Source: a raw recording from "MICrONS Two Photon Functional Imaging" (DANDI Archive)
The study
MICrONS imaged excitatory neurons in about a cubic millimetre of one male mouse's visual cortex (P75-81), at the junction of primary visual cortex and three higher visual areas, over several days. The same tissue was later reconstructed by electron microscopy to relate visual responses to synaptic wiring.

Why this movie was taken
It is one excerpt of many scans tiling the volume, not chosen for what it shows, and may be uneventful. The mouse is awake and head-fixed on a treadmill, with stimuli in its left visual field. Single grey panel: two-photon GCaMP6 fluorescence in excitatory neurons, brighter as calcium rises with firing. One plane 170 µm deep, 1100 x 620 µm, 2.5 µm per pixel (field 6 of 6). 172 frames over 59.56 s, about 0.35 s apart, each averaging 3 raw frames, so fast events are blurred; 0.6 px smoothing, fixed contrast, gamma 0.8, no motion or bleaching correction. Orientation may be rotated or mirrored; area borders are not marked. Screen: sports videos to 23.8 s (changes near 3.8 and 13.9 s), film excerpts 23.9-33.9 and 34.0-44.0 s, sports video 44.1-54.0 s, rendered 3D scene from 54.1 s. Mean treadmill speed is 0.0 cm/s throughout; pupil radius (3 s means) goes from 32, up to 37, to 14 camera pixels by the end.

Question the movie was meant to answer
Which neurons in this plane change fluorescence, when, and does this relate to the stimulus or to the animal's state?

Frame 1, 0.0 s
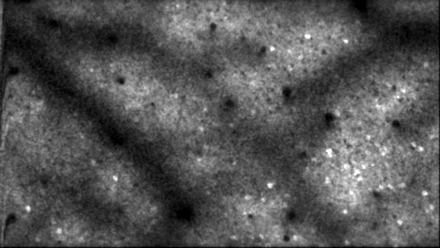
This plane, 170 µm down, most likely lies in layer 2/3 of visual cortex, where pyramidal neurons combine thalamic input relayed through layer 4 with local recurrent and feedback input, then send the result to other layers and visual areas. When one fires, calcium enters through voltage-gated channels and binds GCaMP6, so its soma brightens within a fraction of a second and fades more slowly; sparse firing is typical of this layer. The mottled glow between somata is neuropil, the pooled calcium signal of many dendrites and axons. Blood contains no indicator, so the broad dark bands are probably shadows of surface vessels absorbing light, and the small round holes probably vessels diving through the plane.

At the start the mouse is standing still while a sports video plays. Its pupil radius is 32 camera pixels, small against the 60-70 it reached while equally still in another scan of this session, so arousal is probably low to moderate if the camera view was the same. A few dozen cell-sized spots stand out, densest in the patch enlarged here, while most neurons blend into the neuropil. Those bright cells may be firing, but one frame cannot separate activity from high resting calcium or strong expression, and vessel shadowing shapes the patchiness. The test is which cells change as the clips switch and, separately, as the pupil changes.

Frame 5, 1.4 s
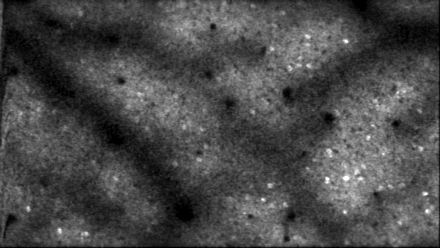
A few neurons are firing at separate moments within the same sports clip, while most of the plane stays quiet. In the densest patch, one soma indistinguishable from neuropil until 0.7 s is among the brightest by 1.0 s and holds to 1.4 s; a cell near the opposite lower corner of the plane also brightens at 1.0 s. In the upper patch another soma lights at 0.3 s and stays bright, joined by a close neighbour by 1.4 s. Rising within one frame and outlasting it fits calcium entering during a short spike burst, then clearing slowly from GCaMP6.

Other cells, including two in the upper patch bright at the start, fade gradually, so at least part of their initial brightness was probably decaying calcium. Several somata barely change and may owe their brightness to expression or resting calcium. The staggered onsets could reflect different features in the moving video or ongoing network activity; with no clip switch here, the frames cannot tell.

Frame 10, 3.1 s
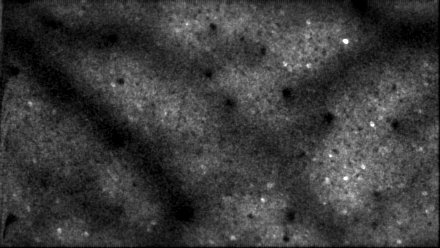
The active set of neurons is turning over while the same sports clip plays: new cells fire as others fall silent, and one builds up calcium. In the densest patch, two somata well apart, one beside a penetrating vessel, light together at 1.7 s and stay bright to 3.1 s; a third, smaller one follows at 2.4 s. Onset within one frame and persistence for over a second fit brief bursts followed by slow calcium clearance, or continued firing.

The upper-patch cell at the tissue edge next to the vessel shadow, already bright, climbs further to about 2.4-2.8 s, which suggests repeated spiking adding calcium faster than it clears. A cell by a vessel in the opposite half climbs from about 2.1 s to 2.8 s and is slightly weaker by 3.1 s.

Meanwhile several somata near the patch's outer edge fade and the neuropil dims across every patch, to about two thirds of its starting level, perhaps as shared input wanes. Capillary and nuclear profiles keep their contrast, so a change of focus is unlikely to explain the dimming. The paired onset may reflect a shared video feature, but one coincidence cannot show it.

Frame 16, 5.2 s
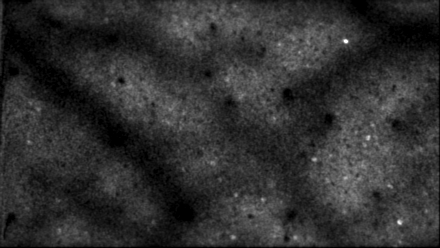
The active set changes around the cut between sports clips near 3.8 s, but only some of the timing fits a response to it. In the densest patch, a soma near the penetrating vessel fires by 3.5 s, before the cut, and the cell on the patch's inner edge also begins a slow climb then, so ongoing activity or the earlier clip must have started both. By 4.2 s, two more neurons have brightened: a smaller cell just beside the first, and one well below the patch, which stays strong to 5.2 s. Visual cortex usually responds within about 0.1 s, so the new scene could have recruited these two and strengthened the inner-edge cell, but one cut cannot exclude chance.

The cells active in this patch at 3.1 s fade over about a second, as expected when spiking stops and calcium is cleared. The upper-patch cell at the vessel shadow stays bright throughout, suggesting continued firing or slow clearance. Neuropil rises slightly before the cut and dims broadly from about 4.5 s, so the cut brought no sustained rise in pooled activity.

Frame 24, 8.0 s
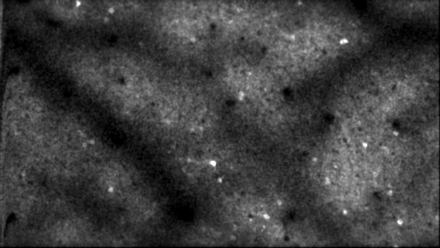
The plane quiets, then many neurons become active almost together. Until 7.0 s, the soma near the penetrating vessel in the densest patch fades into neuropil and the background dims to less than half its starting level, as expected when input and spiking wane. The upper-patch cell and the one below the densest patch stay bright.

From 7.3 s, and clearly by 7.7 s, neurons in several separate patches have brightened along with the neuropil, so local firing and pooled input probably rose together. By 8.0 s more have joined: a central cell becomes one of the brightest, and others light at the densest patch's lower edge. In that patch the brightest soma is a neighbour of the one that faded, not the same cell shifted, because a nearby reference cell stays put.

No clip switch occurs here. The pupil's 3 s mean reaches 37 camera pixels in this interval, its widest so far, so a brief arousal rise without running could be responsible, as could movement within the video. The tissue stays within about a micrometre of its place and small vessels keep their contrast, so movement or refocusing is an unlikely explanation.

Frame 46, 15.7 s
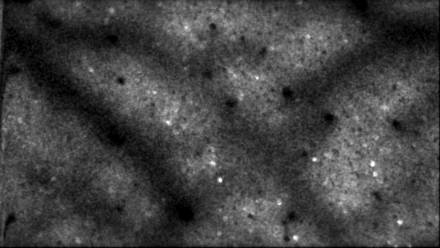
Firing passes between neurons, and the central cell fires in separate episodes rather than continuously. It is bright to 9.8 s, dips at 10.4 s, recovers by 11.1 s, fades to under half by 13.2 s, then is at full strength again at 13.6 s. That return comes just before the cut near 13.9 s, so the new clip cannot have caused it. Its close neighbour brightens at 12.9-13.2 s, while the central cell is weakest, and is strongest around 15.3-15.7 s.

The better candidates for a response to the cut are in and below the densest patch: a soma beside a deeper bright cell lights over 14.3-14.6 s, and the cell below the patch brightens again at 14.3 s. Neuropil rises only slightly and briefly then, so the cut brings no plane-wide surge. The inner-edge cell and the deeper one are bright by 9.8 s and persist past the cut, so neither simply follows the clip change. A cell near the plane's lower edge is strong from 9.8 s onward.

The long-bright upper-patch cell finally declines, slowly, to about half its 8.0 s level by 12.2 s, which favours earlier firing over mere strong expression.

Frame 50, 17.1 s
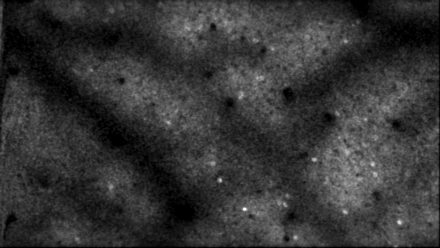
Most of the plane is quieting about two seconds into the new clip, while a few neurons start to fire. Neuropil dims progressively from 16.0 s, most evidently between the vessel shadows, so pooled input is probably waning. In the central pair, the soma within the cluster of smaller cells sinks nearly into neuropil. Its neighbour fades later and less, which suggests longer firing or a larger calcium load to clear. The pair deep in the densest patch and the cell at the plane's lower edge also decline over about a second.

Against this decline, a soma between the central pair and the lower edge jumps at 16.0 s and stays among the brightest, as expected from a spike burst or continued firing. Fainter cells appear together at the densest patch's lower border and across the broad vessel shadow. Their onset lags the cut by about two seconds, so later video content or ongoing activity fits better than the cut itself. A small focus shift could contribute to the general dimming and to the faintest arrivals.

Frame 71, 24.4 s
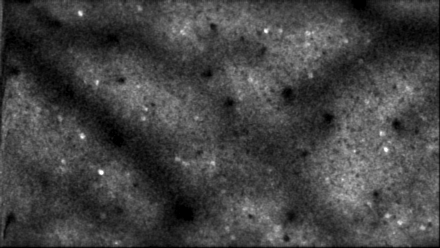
While the plane as a whole stays quiet, a new set of neurons fires during the same sports clip; pooled activity then turns upward in the first frame after the switch to film at 23.9 s. The earlier cell near the lower edge has vanished by 19.5 s and the soma that jumped at 16.0 s has lost over half its signal, consistent with spiking having stopped and calcium clearing.

By 19.5 s, a soma in the densest patch and two neighbours in the upper patch have lit. The densest-patch soma strengthens and stays bright to 24.4 s, outlasting a single brief burst, so it probably kept firing. One upper-patch neighbour persists while the other fades. Across the broad vessel shadow, one cell lights by 20.5 s and two more by 21.9 s. All of these precede the film, as does a small neuropil rise near 22 s.

Neuropil is flat or falling from 22.6 to 23.7 s, then rises by about a fifth at 24.0 s and further at 24.4 s in every patch, as more somata appear, including in the strip between vessel shadows. A rise within half a second of the switch is fast enough for visual drive. The pupil means show no dilation here, although a brief arousal change could be hidden within 3 s averages.

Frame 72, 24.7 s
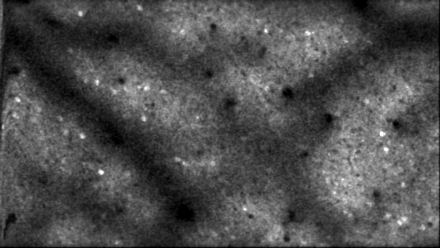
Neurons in several patches continue to brighten about 0.8 s into the film, and the neuropil rises with them in every patch. In the densest patch, the soma nearest the penetrating vessel, faint at 24.4 s, becomes as bright as its already active neighbour, which holds steady without moving sideways. This is the best candidate for a new spike burst, or for faster firing in a cell already active. A smaller cell lower in the patch also appears, as do several between the vessel shadows and a pair at the plane's far edge, while an upper-patch soma fades as a nearby one strengthens.

A fine capillary in the densest patch stands out more against the brighter neuropil, but it was already there, and small vessels and nuclei across the plane keep their contrast between the two frames. The new arrivals therefore probably reflect rising calcium rather than cells moving into focus. The scattered brightening fits a response to film; an arousal change too brief to show in the pupil averages remains an alternative.

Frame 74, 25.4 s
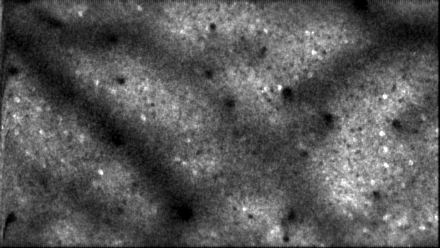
Activity is spreading to new neurons about 1.2-1.5 s into the film, while several earlier ones fall silent. In the densest patch, a soma just below the already active pair lights at 25.1 s and stays bright. A fourth, toward the patch's upper edge, and two or three weaker cells follow by 25.4 s. Beside the penetrating vessel nearest the centre, a soma also appears at 25.1 s and persists, as does one in the upper patch, and another near that central vessel strengthens next. These abrupt onsets are best explained by spike bursts.

Neuropil rises across the plane to nearly twice its level before the film, most brightly in the densest patch, so pooled input probably increased too. Meanwhile an upper-patch pair and cells between the vessel shadows fade, so this is recruitment with turnover, not uniform excitation. The staggered onsets suggest changing film content or recurrent activity more than one response to film onset; arousal could add to them. Fine vessels and nuclei stay in view, so the recruitment is unlikely to be a change of depth.

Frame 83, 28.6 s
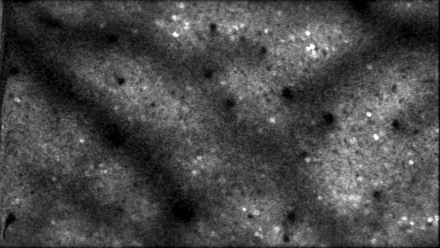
The active set turns over by more than half within the same film clip, and firing becomes concentrated among neighbouring cells in the upper patch. The two somata near the central vessel fade from 25.8 s and are mostly gone by 26.8 s, as a neuron just below them brightens at 26.5 s, stays strong to 27.9 s, then weakens. This fits two short bursts ending and a longer one beginning.

By 27.2-27.5 s, tight groups have brightened at opposite ends of the upper patch and remain bright at 28.6 s. Neighbours active together may share input, although mouse visual cortex often mixes tuning preferences locally.

In the densest patch, most of the earlier column of active cells fades, while two others become its brightest; a reference soma stays in place, so this is not a sideways shift. Neuropil holds the highest level yet from 25.1 to 27.9 s, then falls by about a quarter by 28.6 s while these selected somata stay lit, so pooled input is probably waning. With the plateau lasting about three seconds and new cells joining throughout it, changing film content or recurrent activity fits better than the switch alone.

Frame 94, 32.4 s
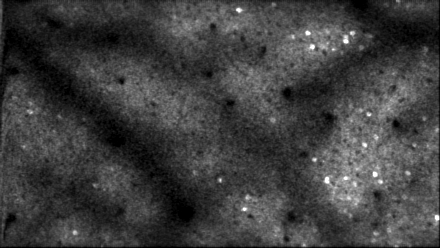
Firing shifts between local groups of neurons within the same film clip, and the brightest cells gather in the densest patch and one end of the upper patch. The groups at the upper patch's opposite end and beyond the densest patch's lower border fade over one to two seconds, as expected once spiking stops and calcium clears. At the surviving end of the upper patch, the cell at the vessel shadow that was bright through the first ten seconds lights again at 28.9 s, and others join by 30.7 s; several are still bright at 32.4 s, which favours continued or repeated firing.

In the densest patch, a close pair of neurons near the inner edge brightens faintly at 28.9-29.3 s and becomes intense by 30.7 s, along with a nearby cell. A soma above the lower vessel lights at 31.0 s, its neighbour strengthens by 31.7 s, and the inner-edge cell that was bright in the second sports clip climbs again to 32.4 s. Such sequential recruitment fits changing film content or recurrent drive. One soma in the upper part of the patch decays to 30.7 s and jumps back by 31.3 s while others hold steady, which fits renewed firing. Strong somata persist as neuropil wanes toward 32.4 s, so selective firing outlasts the pooled activity.

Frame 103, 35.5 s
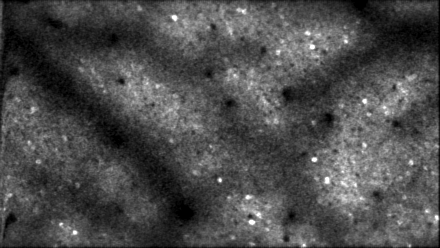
The plane quiets through the end of the first film clip, then many neurons and the neuropil become active together about 0.8-1.5 s into the second. Neuropil and most bright somata decline until 34.5 s, as expected when input wanes and calcium clears. The inner-edge cell of the densest patch stays bright throughout, so it probably kept firing.

By 34.8 s, a soma beside a small vessel in that patch's upper part lights, and a cell nearer its centre begins to rise, becoming strong by 35.5 s. An upper-patch soma lost in neuropil since 34.1 s is bright again, suggesting a second firing episode, and new cells appear near the plane's upper and lower edges.

Neuropil rises across separate patches while vessels stay in place, so shared drive fits better than focus shift alone. Activity also broadened soon after the first film began, but the delay here exceeds normal visual latency and the 8.0 s surge had no switch. Later film content, recurrent activity or arousal therefore remain possible.

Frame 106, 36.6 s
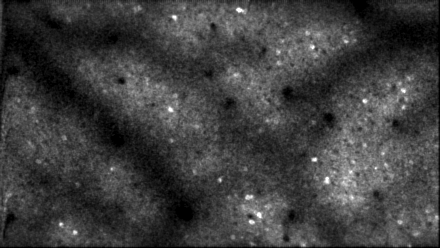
The surge of pooled activity proves brief: neuropil is still bright at 35.9 s but dims across all patches by 36.6 s, while a small new set of neurons fires. In the strip beside the broad vessel shadow, a soma lost in neuropil at 35.5 s becomes bright by 35.9 s and stays so, and a weaker cell lights on the shadow's far side. A neuron in the densest patch's outer upper part brightens over 35.9-36.2 s and persists, and cells at the plane's upper edge strengthen. Abrupt onset and persistence against a falling background fit spike bursts, with some cells probably still firing.

Meanwhile an upper-patch soma and the cell below the central region fade over about a second, consistent with calcium clearing. Broad input has probably waned about 2.5 s into the film, leaving selective firing driven by its content or by local recurrence. A short arousal fluctuation remains possible, since the 3 s pupil averages would blur it; a slight depth change may add to the dimming.

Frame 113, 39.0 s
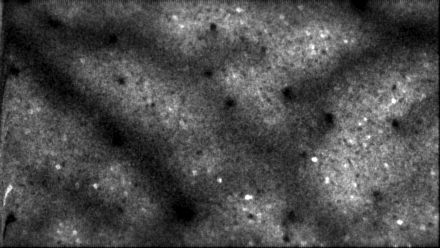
Pooled activity rises again 3.6 s into the film and, after a dip, once more at 5 s, while firing passes to other neurons. Neuropil brightens at 37.6-38.0 s, falls back at 38.3-38.7 s, and rises again at 39.0 s, most clearly in the densest and upper patches, so shared input has probably returned in two waves without a clip switch.

In the strip beside the broad vessel shadow, a neighbour of the active soma joins it at 36.9 s. The two stay bright to 37.6 s and largely fade by 38.7 s, which fits overlapping bursts followed by calcium clearance. Across that shadow, two neurons become bright by 38.3 s and persist. In the densest patch one soma fades by 37.6 s as another lights deeper inside, and a third appears abruptly at 39.0 s; the cell at the patch's inner edge stays bright, suggesting continued firing.

Somata fading as neuropil rises argues against uniform excitation. Later film content or recurrent activity could drive this, and a brief arousal change cannot be excluded. Fine vessels keep the same contrast throughout, so a change of depth is unlikely to account for the gains and losses.

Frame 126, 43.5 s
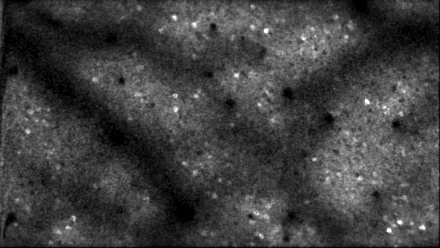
Pooled activity climbs to a sustained high late in the second film clip and many widely separated neurons fire during it; both ease by the end. Neuropil stays raised from 39.4 to 42.5 s, apart from a brief dip near 41.3 s, at close to the level reached in the first film, then falls by nearly a third by 43.5 s. No clip switch occurs, leaving film content or recurrent drive as candidates; the pupil means stay small and nearly flat, so they give no sign of rising arousal.

Near the plane's lower edge, several neurons join an already bright soma by 39.7-40.4 s; that soma fades by 42.1 s as its neighbours stay bright, so activity passes within the group. At the corner below the densest patch, one neuron lights at 40.8-41.1 s beside a cell already bright, others follow, and four are bright by 42.8 s. Between the vessel shadows, one soma lights by 42.1 s and two more by 42.8 s, when upper-patch cells also strengthen.

The inner-edge cell of the densest patch drops to about half from 41.8 s, consistent with waning spiking, while another soma there is bright from 40.8 to 43.2 s. Selected somata at the corner stay strong as neuropil dims, so selective firing again outlasts pooled input.

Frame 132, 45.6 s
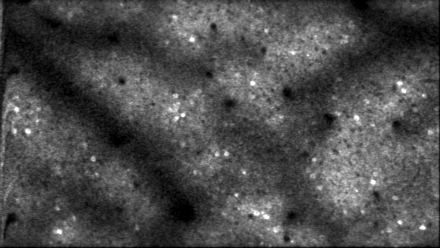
The plane falls quiet as the film ends, then a largely different set of neurons fires about 0.8-1.5 s into the new sports video, together with a rise in pooled activity. Between the vessel shadows, the previously bright somata fade through 44.6 s, as expected when spiking stops. A cell just below them lights abruptly at 44.9 s and a close neighbour joins by 45.6 s, while a pair further along the strip climbs over the same frames, suggesting repeated spiking. Two neurons in the densest patch's upper part begin to light at 44.9 s, and groups near the tissue margin and lower edge follow at 45.3-45.6 s.

Neuropil creeps up from 44.6 s and is clearly brighter in separate patches by 45.6 s. Broadening within about 1.5 s has now followed three switches in a row, which strengthens a stimulus link, although pooled activity also rose within clips. Here and at the second film the rise took about 0.8 s to become clear, whereas it began within half a second of the first film, so the first visual volley alone does not explain all three. Later video content or recurrent amplification could add the delay; the pupil means show no dilation.

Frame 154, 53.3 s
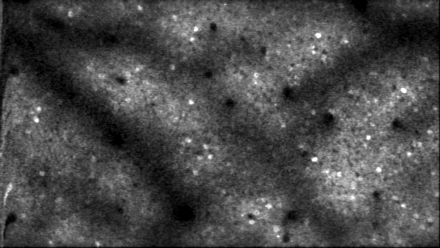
Pooled activity peaks 2-2.6 s into the sports clip, then firing passes through different neurons, one local group at a time. Neuropil climbs to 46.0-46.7 s, near its highest levels, and drops by 47.0 s, so shared input was probably strong but brief. It rises again at 48.8-49.1 s and at 50.2-50.9 s without a switch, then eases as scattered somata stay lit.

Between the vessel shadows, the cluster active at 45.6 s fades by 48.1 s, while a soma further along lights at 46.7 s and is mostly gone by 49.8 s. Two neurons beside a small vessel light at 48.8 s, stay intense to about 50.9 s and have faded to half by 53.3 s, consistent with spiking ending and calcium clearing. Meanwhile a pair lower in the strip appears by 50.5-51.2 s and persists, suggesting continued or repeated firing.

The cell at the densest patch's inner edge, weak since about 42 s, is bright again from 47.0 s, so it was probably re-engaged. With no switch, video content or recurrent drive fits this turnover. The pupil means stay at 15 camera pixels throughout, so changing arousal is not an evident cause. A curved process at the tissue margin brightens strongly from 48.4 s, which may itself be calcium in a dendrite.

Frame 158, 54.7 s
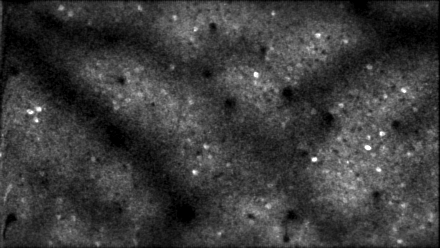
Firing passes to new neurons just before the switch to the rendered scene, so most of this turnover is not a response to it. In the densest patch, two somata light at 53.6 s, about half a second before the new scene; one intensifies by 54.0 s and stays among the brightest, suggesting further spiking. Their neighbour fades over the same frames, while the inner-edge cell remains bright. A neuron in the central upper region also jumps at 53.6 s and persists, and a soma at the lower end of the strip between vessel shadows strengthens over 54.0-54.3 s as others there fade.

The best candidates for a scene response are two cells near the tissue margin: one brightens from 54.3 s, and a neighbour becomes intense by 54.7 s. Neuropil meanwhile dims across the plane, starting in the last frame of the sports video, so the switch has not raised pooled activity and does not itself account for the start of the decline. Waning video drive is the likelier explanation; the pupil has been about this small since 42 s, through much busier periods, so lower arousal is not evident.

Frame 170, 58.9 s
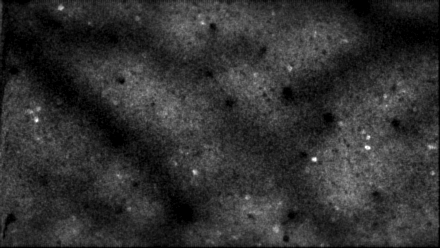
The plane quiets during the rendered scene, with only a few neurons still firing by 58.9 s. Neuropil falls until 55.0 s, recovers partly to a small peak at 56.4 s, then declines again; it never surges in the first 1.5 s, unlike after the three previous switches. That weakens my earlier suggestion that a switch reliably broadens activity. Other work links pupil dilation in still mice to stronger visual responses [PMC5854659], but the pupil here is only about one camera pixel smaller than during the busy clips just before, so low arousal alone is a poor explanation. A less effective stimulus remains possible, and this excerpt cannot test it.

The two margin cells I proposed as scene responders fade over 56.4-57.5 s; a third beside them fades later and lights again at 58.5 s. In the densest patch, several somata fade over one to two seconds, consistent with calcium clearing. The inner-edge cell and a central one both dip near 57.1-57.5 s and then brighten again, probably by renewed firing. A soma beside the penetrating vessel nearest the centre lights at 56.1 s and wanes by 58.9 s, and cells at the tissue edge appear by 57.8-58.2 s.

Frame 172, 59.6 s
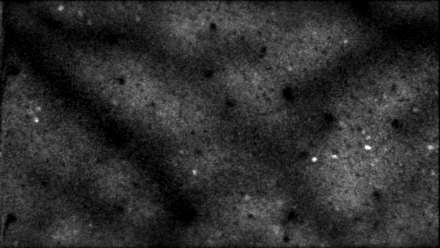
The plane keeps quieting to the end of the excerpt, about 5 s into the rendered scene, yet one more neuron probably fires. In the densest patch, a soma between the inner-edge cell and the bright central one is indistinguishable from neuropil at 59.2 s and bright at 59.6 s. This fits a spike burst, but the recording stops before its persistence can be checked. The two flanking cells stay bright, suggesting continued firing, while the central one's neighbour fades, as does the soma beside the penetrating vessel, consistent with calcium clearing. Neuropil dims slightly while small vessels and nuclei keep their contrast, so the losses are not explained by a change of depth.

Over the minute, sparse, changing sets of neurons fired within every clip. Three of six switches were followed by clearly broader activity; the first two were followed by little and the last by none. The final quiet comes with a small pupil, but much busier periods had one almost as small, so its cause remains open.

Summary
Excitatory neurons, probably in layer 2/3, combine visual, local and feedback input and fire sparsely. Spikes admit calcium that brightens GCaMP6 in the soma; neuropil reports pooled activity in dendrites and axons. Throughout the minute, small sets of neurons lit, often within one frame, and typically faded over one to a few seconds as others took over, so membership changed within every clip.

Pooled activity fell over the first 7 s, then neuropil and scattered somata rose together at 7.3-8.0 s without a switch. The strongest episode began in the first frame of film at 24.0 s, nearly doubled the neuropil by 25.4 s and lasted to about 28 s. Others followed at 34.8-35.9 s, 37.6-38.0 s, 39.0-42.5 s (almost as strong, mid-clip) and 45.3-46.7 s, with smaller rises near 49 and 50.5 s. Between them pooled signal waned while selected somata stayed bright, as at 32.4 and 43.5 s. After the rendered scene began at 54.1 s, only a small rebound at 56.4 s interrupted the decline; by 59.6 s neuropil was as dim as at 7.0 s. Bleaching cannot be the main cause, since it had recovered from that level before.

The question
Partly. The movie shows well which neurons changed and when: compare 15.7, 28.6, 43.5 and 59.6 s, where different somata dominate. Small vessels and nuclei kept their places and contrast throughout, so most changes are not focus or movement. The link to the stimulus is suggestive but weak. Three of six switches were followed within 1.5 s by rises as large as those at only about a tenth of other moments, but the two early cuts brought little, the last switch none, and strong rises at 7.3-8.0 and 39.0-42.5 s had no switch. In three other scans of this mouse, only one of 18 switches stood out this way. Moving content could drive the turnover within clips, but no clip repeats here. State explains little: the mouse stood still, and a wider pupil did not go with more activity. The 7.3 s rise fell in the widest pupil period, but 16-21 s was quiet with a fairly wide pupil, and 39-54 s was busiest with one nearly as small as at the quiet end.

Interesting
1. A neuron at the densest patch's inner edge was bright from about 9 to 16 s, 32 to 41 s and 47 s to the end, and weak between (about 18-31 and 42-46 s). It may have broad tuning, slow local or feedback drive, or long-lasting calcium. I am sure of the episodes, not their cause. Repeated clips with targeted electrical recording would test this.

2. Neighbouring neurons were active together at both ends of the upper patch (28.6 s) and at the corner below the densest patch (42.8-43.5 s). Once plane-wide changes are removed, however, cells 20-50 µm apart were no more correlated over the minute than cells hundreds of micrometres apart, so these groups may be chance or passing shared input; low confidence. Longer recordings compared with the reconstructed synapses would test shared input.

3. The three post-switch rises differed in timing: at the first film neuropil rose within half a second and kept growing for over a second, while at the second film and the last sports video it took about 0.8 s. Early content may have driven the first directly, with recurrent amplification or later content behind the others; low confidence from three cases. Many repeated switches at varied content, with frame-by-frame pupil traces, would separate these.

